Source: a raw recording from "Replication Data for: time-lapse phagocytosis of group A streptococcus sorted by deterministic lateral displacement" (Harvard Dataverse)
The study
The authors sort clusters of group A Streptococcus by size in a microfluidic deterministic lateral displacement device, then film human neutrophils with the sorted fractions.

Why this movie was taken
It is one of two fields of the small fraction (singlets, doublets and clusters up to about 10 µm); two other fields show large clusters. There is no bacteria-free control. The bacteria are heat-killed. Per the paper, they were settled on a coated coverslip, live neutrophils were added, and imaging began about 30 min later at 37 C, 5% CO2; no later stimulus is recorded. Grey is DIC; green is Oregon Green 488 on the bacteria (a dye that can bleach, not a viability reporter); blue is Hoechst 33342 in nuclei, where bright bacteria may show faintly. Single panel, widefield, one plane, so material above or below focus is blurred or missed, and overlap does not distinguish attached from internalised bacteria. There are 61 frames, one every 2 min (one interval of 142 s), from 0 to 120.4 min. The field is a crop about 243 µm wide. Fluorescence is smoothed and background-subtracted, with fixed contrast and no bleach or drift correction.

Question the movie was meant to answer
How do neutrophils and bacteria from the small fraction behave together over two hours, and do the cells take bacteria up?

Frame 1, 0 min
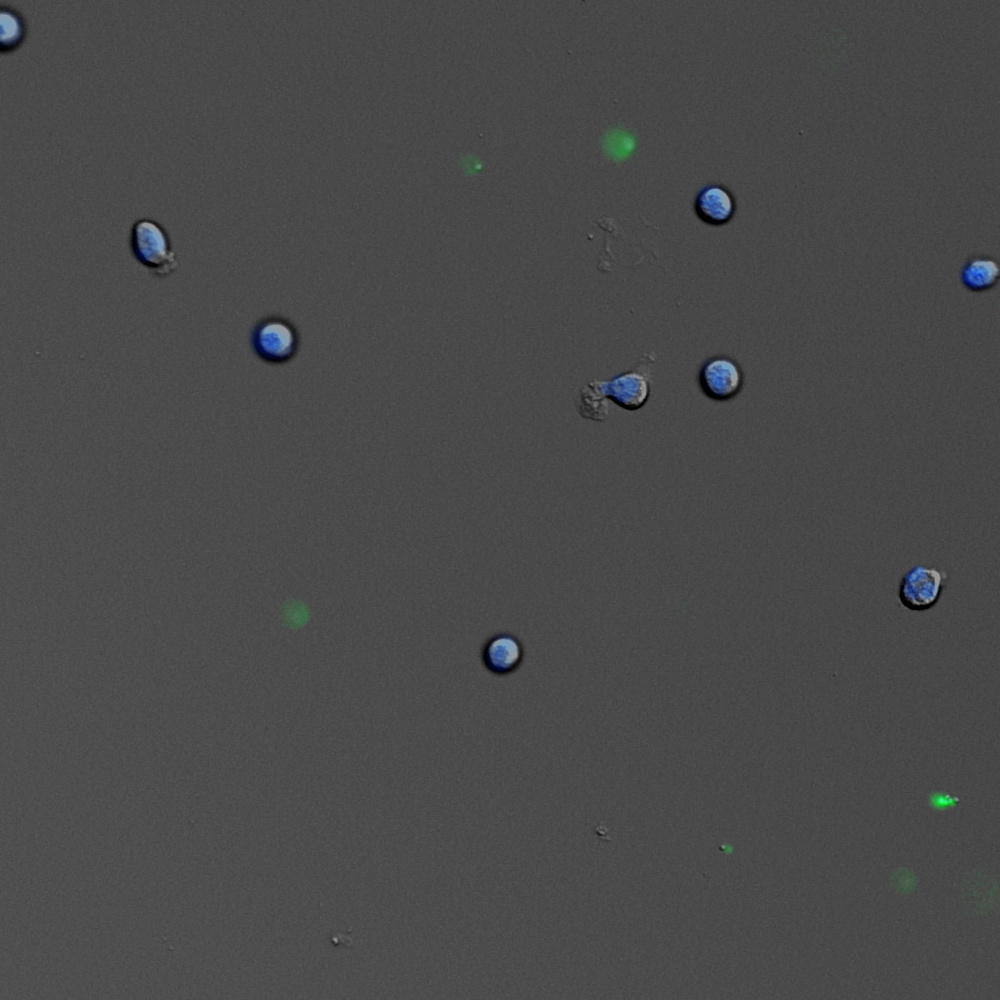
Human neutrophils hunt by crawling: chemoattractant receptors bias Rac-driven actin assembly toward a ruffled front, while RhoA and myosin II contract the rear. On contact, Fcγ and complement receptors (if the target is opsonised) or pattern-recognition receptors can trigger an actin cup that closes into a phagosome. Group A Streptococcus normally resists this with M protein, capsule and secreted toxins. Heat-killed bacteria cannot divide or make new toxin, so the test here is whether neutrophils find and engulf small, passive targets.

About 30 min after addition, the neutrophils are mixed in activation. Of nine Hoechst-positive cells, about five are still round, roughly 10 µm wide and apparently weakly spread. The central cell is clearly polarised, with a broad, ruffled lamella on one side and a thin, tail-like process on the other, its nucleus drawn toward the lamella. Another cell is elongated with a small ruffle, and one or two more have slight protrusions. The coated glass alone could cause this spreading.

The Oregon Green-labelled bacteria are sparse, several of them blurred and so probably out of the focal plane. None overlaps a neutrophil; the brightest small cluster lies about 50 µm from the nearest cell, so no uptake is evident yet.

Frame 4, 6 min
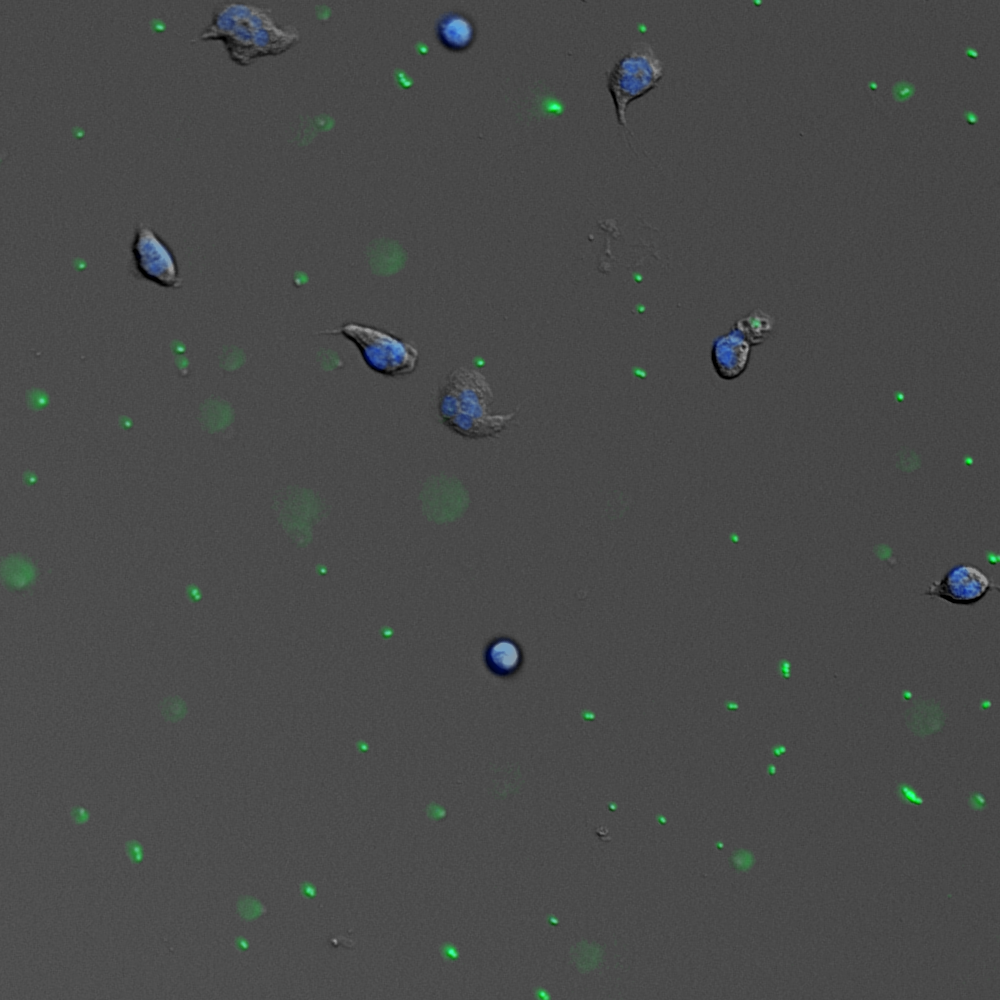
Bacteria are now reaching the focal plane and the neutrophils are waking up. Bacteria rise from a handful to dozens, and several hazy spots sharpen in place, so most were probably still suspended at 0 min. The early sparseness was incomplete settling, not a low dose.

Three of the round cells have polarised. The cell to the left of centre stayed round until 4 min, then formed a broad front and thin tail and moved about 25 µm in 2 min. The central cell crawls at roughly 10 µm/min and turns as it goes. Another round cell glides at a steady 20-25 µm/min or so without changing shape, so fluid drift probably carries it.

The clearest encounter is right of centre: a round cell raised a small ruffle at 4 min, and by 6 min a pseudopod covers the spot where a bacterium lay, with bacterial signal among vacuole-like rings. This suggests capture, possibly early engulfment, but overlap cannot prove internalisation. Bacterial cues or the coated glass could drive the activation.

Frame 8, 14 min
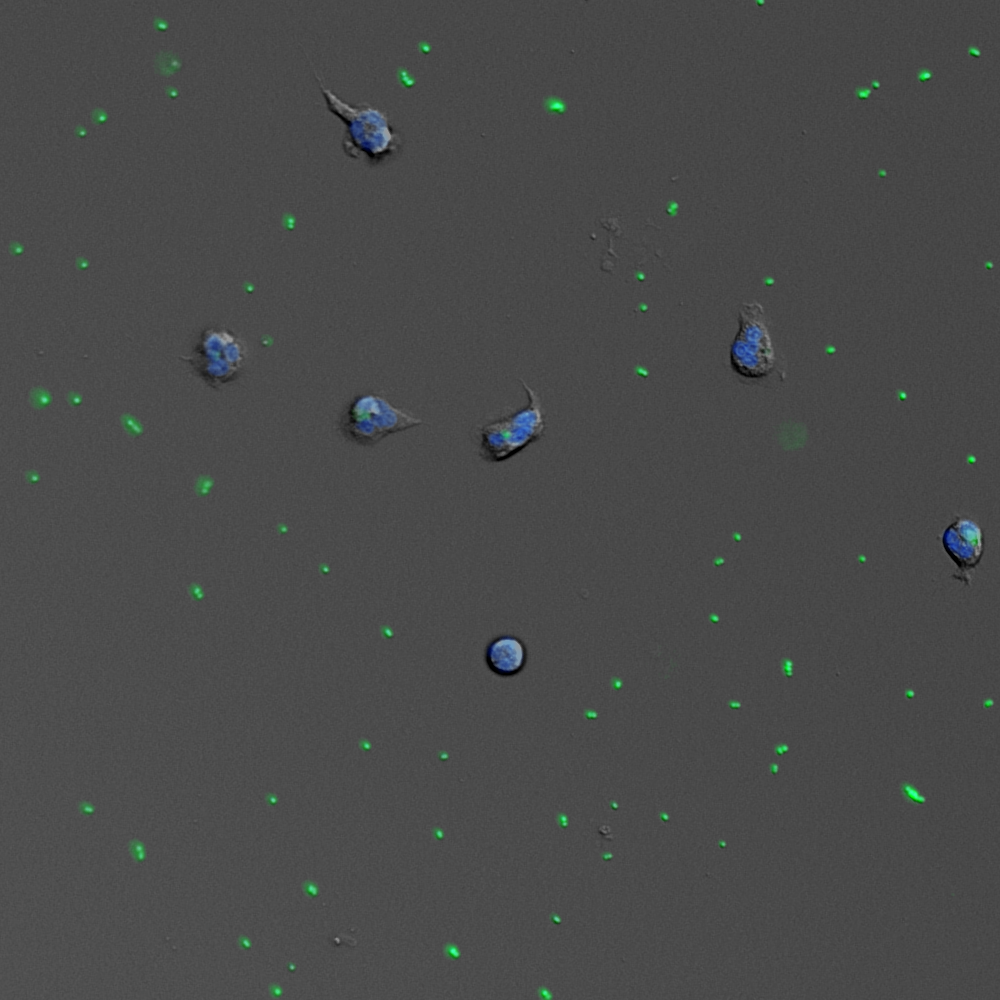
Neutrophils are now collecting bacteria as they crawl. By 8 min the cell that began left of centre had moved about 25 µm, front first, onto the bacterium beside the central cell. That signal then travels with the cell through every turn to 14 min, next to the lobed nucleus. The central cell reversed course and advanced about 20 µm between 10 and 12 min over two bacteria, and bacterial signal then moved with it, so the two cells have swapped places. The left cell picked up one by 10 min, though its signal is faint by 14 min, and by 14 min the right-edge cell covers the bacteria beside it.

Co-movement shows firm capture and probably phagocytosis, with actin closing around targets small enough for one cup, but surface attachment remains possible. The approaches could be chemotaxis or chance encounters.

The 6 min capture right of centre now looks less certain, because that cell keeps only a small, dim granule beside its nucleus. The lower round cell stays inactive, and bacteria around it remain untouched. Few hazy bacteria are left, so the first wave of settling is slowing.

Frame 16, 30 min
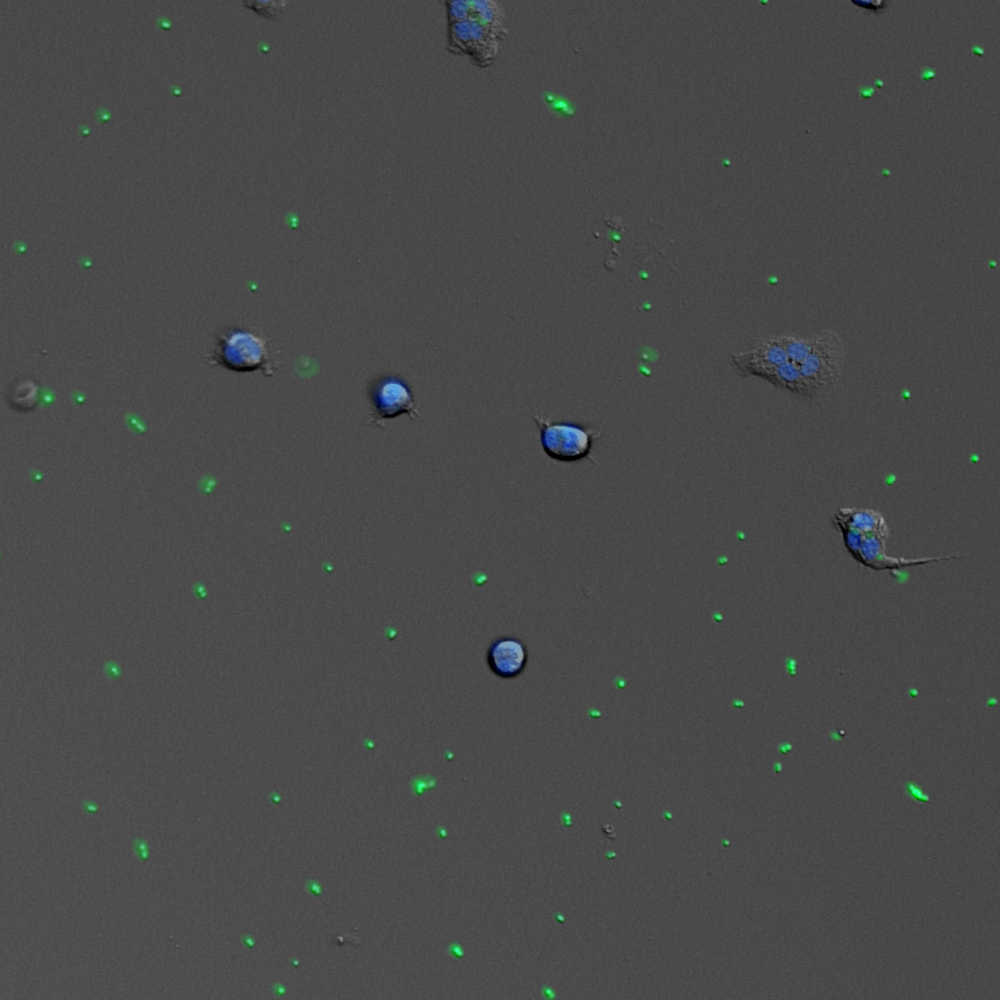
The neutrophils keep harvesting bacteria, then diverge in shape. By 16 min the upper cell had crawled about 15 µm onto one of two neighbouring clusters; by 18 min both are gone from the glass and bacterial signal travels within its outline. Between 26 and 28 min the right-edge cell moved about 25 µm inward over another bacterium, trailing a long tail, probably a rear slow to release adhesion.

The right cell also takes a settled bacterium: by 26 min a raised lobe covers it and the glass is bare, at 28 min the signal lies among the nuclear lobes, and at 30 min it is gone, leaving only a dim granule. Release or loss from focus could explain that.

In the now-central cell, which began left of centre, captured signal stays strong to 20 min, then drops within 2 min as the cell stretches; its neighbour, the original central cell, also dims. Free bacteria stay bright, so bleaching by light is unlikely. So abrupt a drop fits focus, shape or unseen release better than slow dimming by acid, oxidants or proteases.

By 30 min these two and the left cell had rounded on short retraction fibres, while the right cell spread thin. The now-central cell had also rounded at 24 min and respread by 28 min, so rounding need not mean death. The lower round cell remains inactive. New clusters still land away from cells.

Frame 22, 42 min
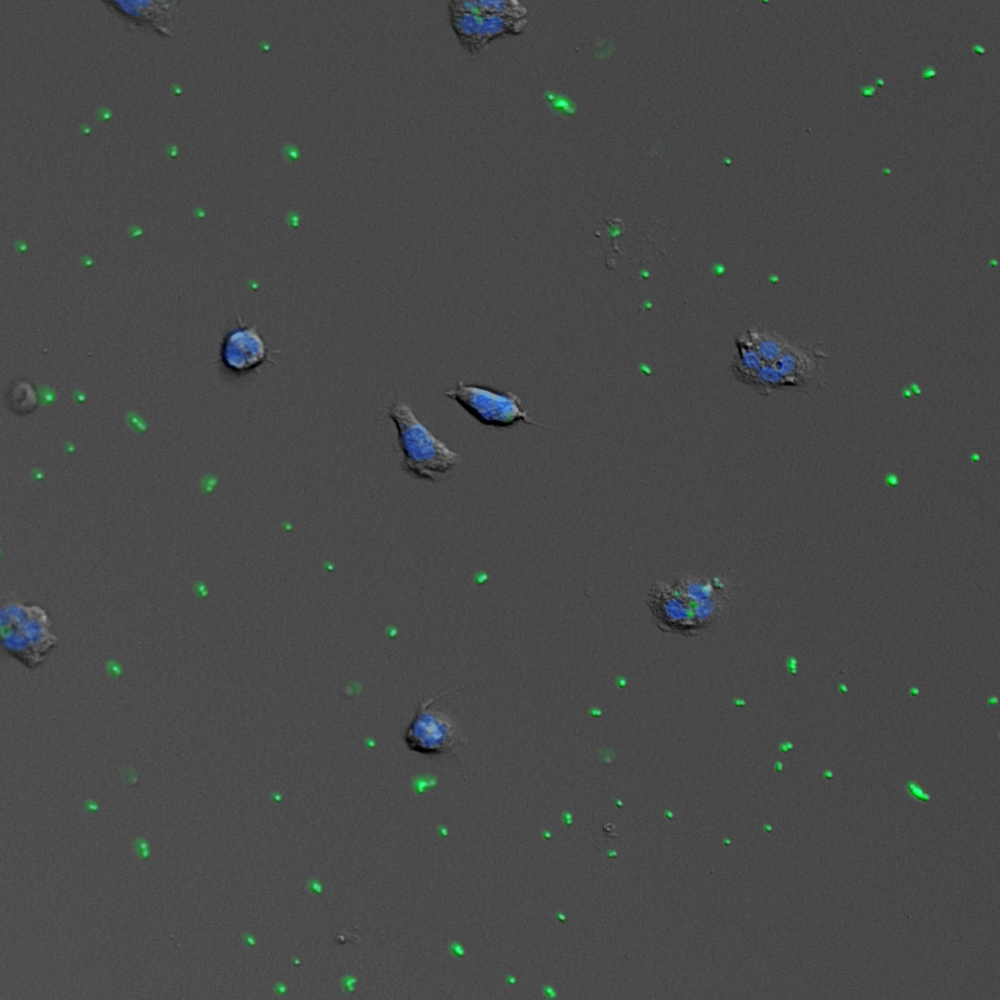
The most active forager here is the right-edge cell, which sweeps inward at roughly 3-5 µm/min. Between 34 and 40 min, four bacteria vanish from the glass as it reaches them, while bright signal accumulates around its nuclear lobes. This fits repeated cup formation and phagocytosis. Another signal trails at its rear from 38 min, perhaps on retraction fibres, so not everything it carries need be inside. A cell entering at the upper left likewise covers a settled cluster at 40 min and leaves the glass bare by 42 min.

The lower round cell was quiescent, not dead: between 38 and 40 min it spread, polarised and moved about 15 µm. By 42 min it has moved about 11 µm more, tail behind, and a single bacterium in its path is gone from the glass, its probable first capture, although no distinct cargo shows inside. It now lies near a large cluster, by chemotaxis or chance. Late activation after bacteria had long lain nearby suggests a slow-building or cell-specific threshold.

The central cell respread by 32 min, and the left-of-centre cell alternated between round and spread, as if repeatedly rebuilding adhesion and actin polarity. The central cell's signal is somewhat clearer by 40 min with no obvious new capture, so focus or shape probably explains some of its earlier fading. Bacteria still keep landing.

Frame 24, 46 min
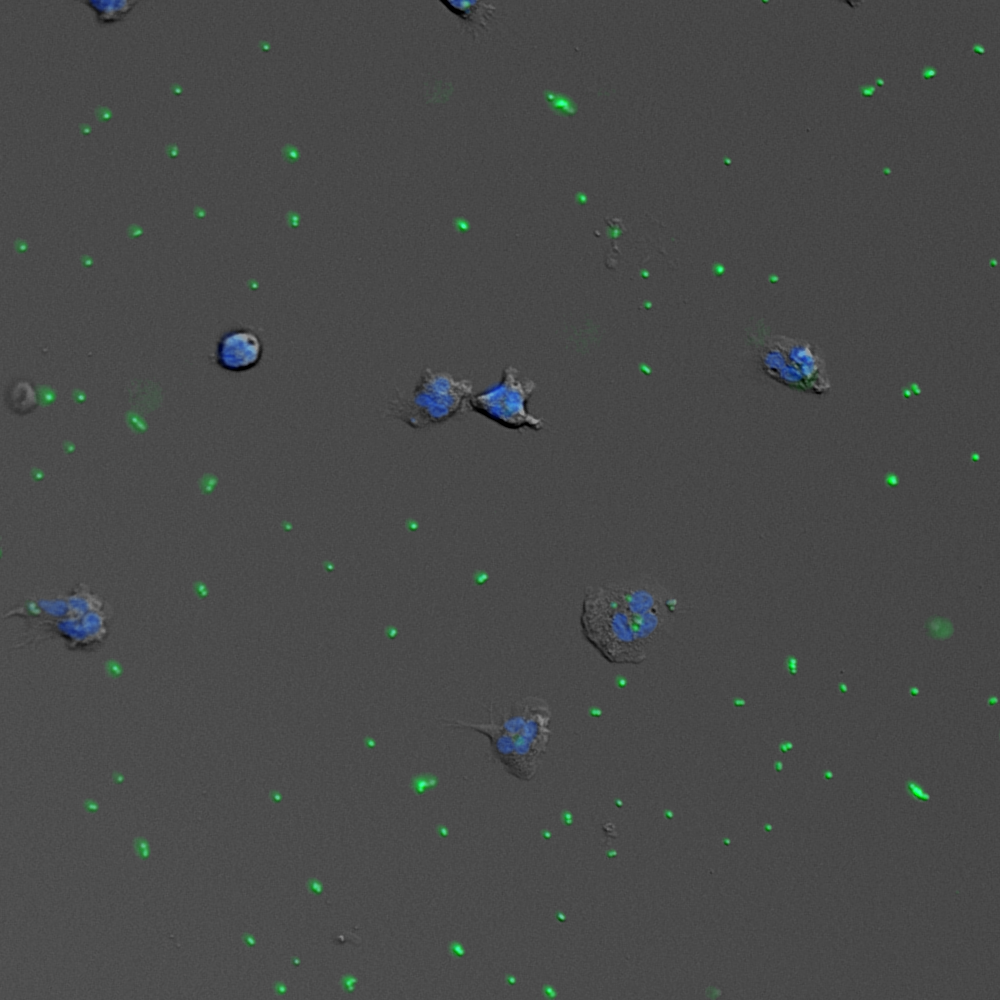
The late-activated lower cell is now foraging well. After 44 min it shot forward about 20 µm in 2 min, spreading a broad front and stretching its rear into a long tail. It covered a bacterium that had just landed beside it, and by 46 min bacterial signal sits between its nuclear lobes, so it has captured and perhaps engulfed it. Because the cell left the large cluster behind, my suggestion of chemotaxis toward that cluster is weakened.

The former right-edge cell advanced about 16 µm behind a widening lamella, holding its cargo near the nucleus. The signal at its rear follows outside the cell body, so it is probably tethered by retraction fibres rather than engulfed.

One central neighbour rounded by 44 min, then respread by 46 min against the other: rapid remodelling, not death. The round cell to their left lost its retraction fibres and stays put. A faint, grainy haze of bacterial signal covers part of the right cell at 46 min with no source on the glass; it resembles the out-of-focus bacteria still drifting overhead, so it is probably not a capture.

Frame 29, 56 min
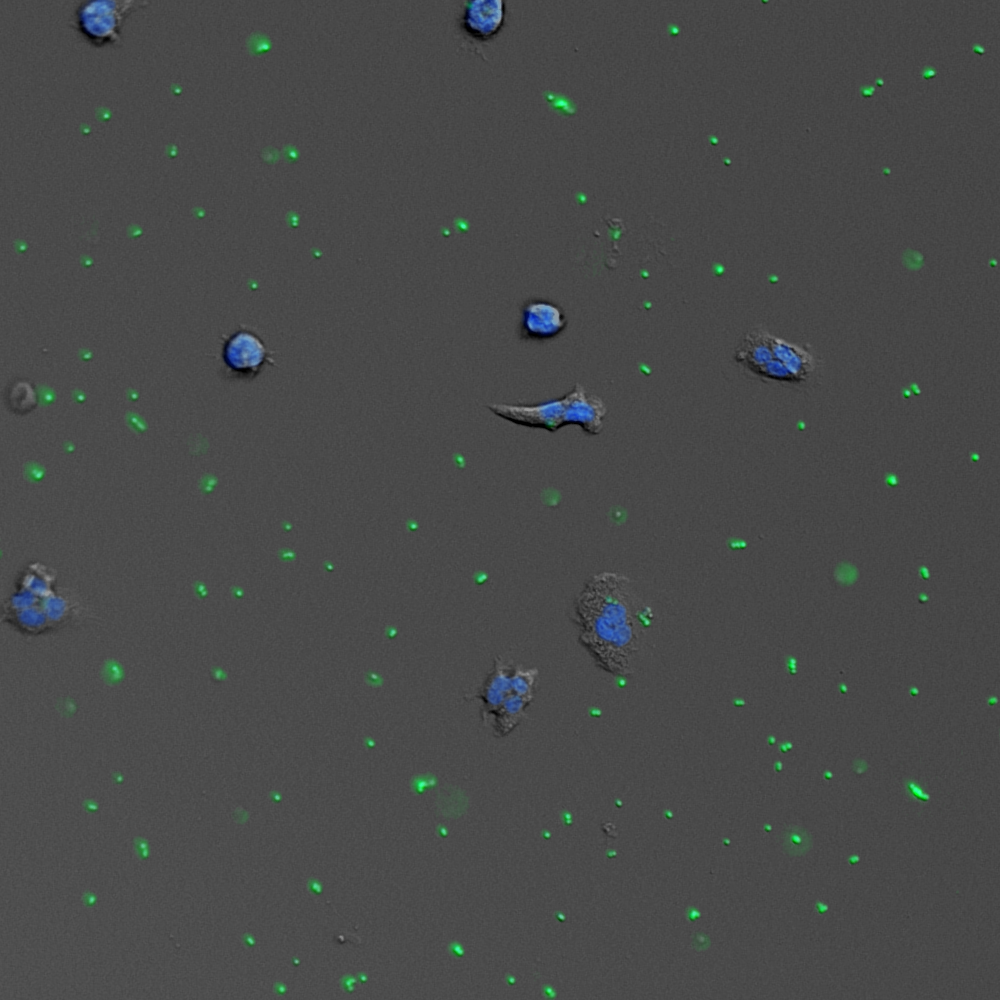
Harvesting has largely paused: the neutrophils keep remodelling, but no settled bacterium clearly leaves the glass, while new ones land and hazy ones still arrive. Supply now outpaces capture.

The former right-edge cell has stopped sweeping and spreads almost in place. Between 46 and 52 min, much of its signal shifts from between the nuclear lobes to the cell margin, beside the tethered signal. Some cargo may therefore be surface-bound and swept rearward by cortical flow, although phagosome transport could look similar. Its edge touches another bacterium without removing it, so contact alone is not enough here.

The late-activated cell repeatedly rounds, respreads and reverses, with little net travel; its bacterial signal becomes hard to see. The central pair separates: one apparently crawls about 35 µm by 52 min, then rounds, while the other stretches behind a new front, probably because its rear detaches slowly.

The right cell's signal was gone by 48 min, so lasting capture at 46 min is unlikely.

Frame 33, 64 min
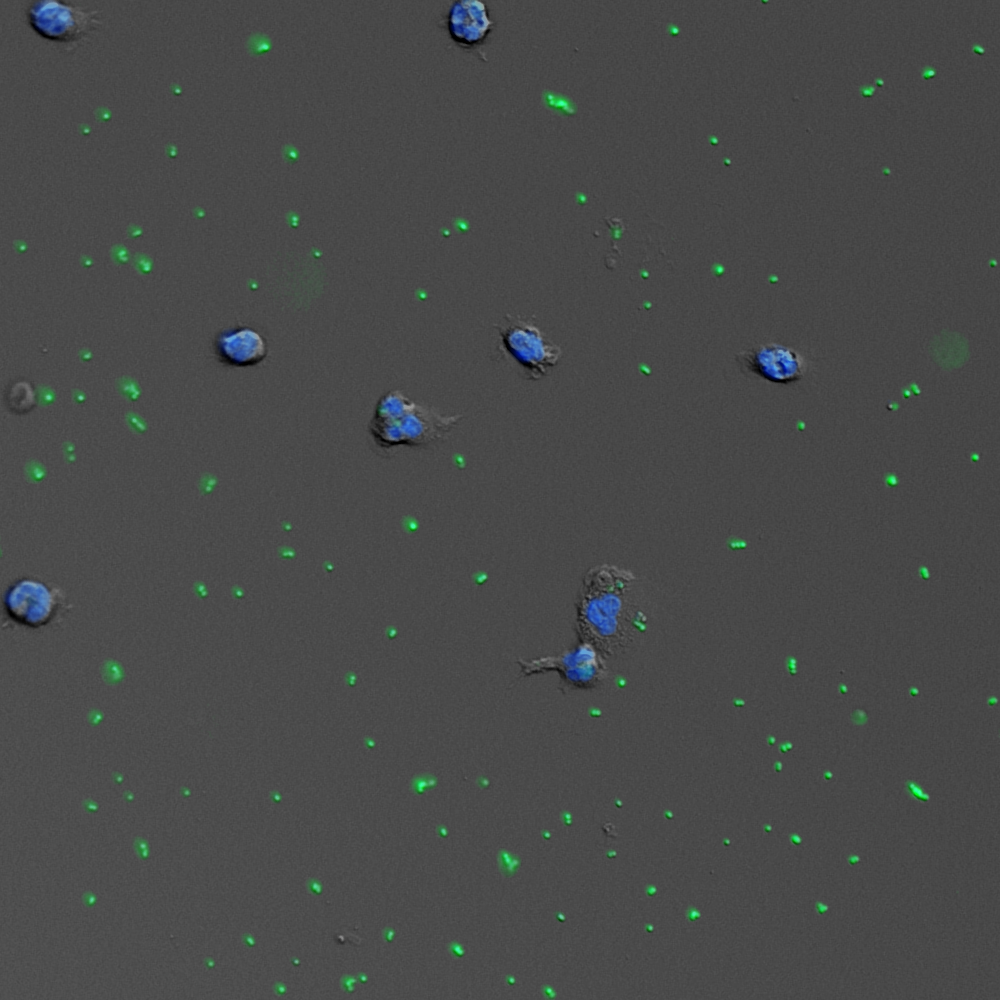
Foraging resumes, with two neutrophils making probable captures. The elongated central cell is steering to one side when a newly landed bacterium appears against its flank at 58 min. By 60 min the cell has reversed, pulling its old tail in and trailing a new one opposite, and bright signal rides at its leading margin. It travels nearly 40 µm in all, and by 62-64 min the signal lies between its nuclear lobes. That inward shift fits phagocytosis, though the cell already carried some cargo. Contact may have re-biased Rac toward that side, but this cell type reverses spontaneously too.

The late-activated cell rounds at 60 min, then crawls 5-7 µm/min. By 64 min it abuts the large spread cell and covers a bacterium that landed at 58 min.

The right cell shows vacuole-like rings without bacterial signal, perhaps macropinosomes, before contracting. Other cells keep rounding and respreading.

A few bacteria seen far from any cell are gone 2 min later, but these had only just arrived and were still drifting or settling. Bacteria that have settled stay put unless a cell reaches them, so a bare patch under a passing neutrophil is good evidence that the cell picked the target up, though not that it engulfed it.

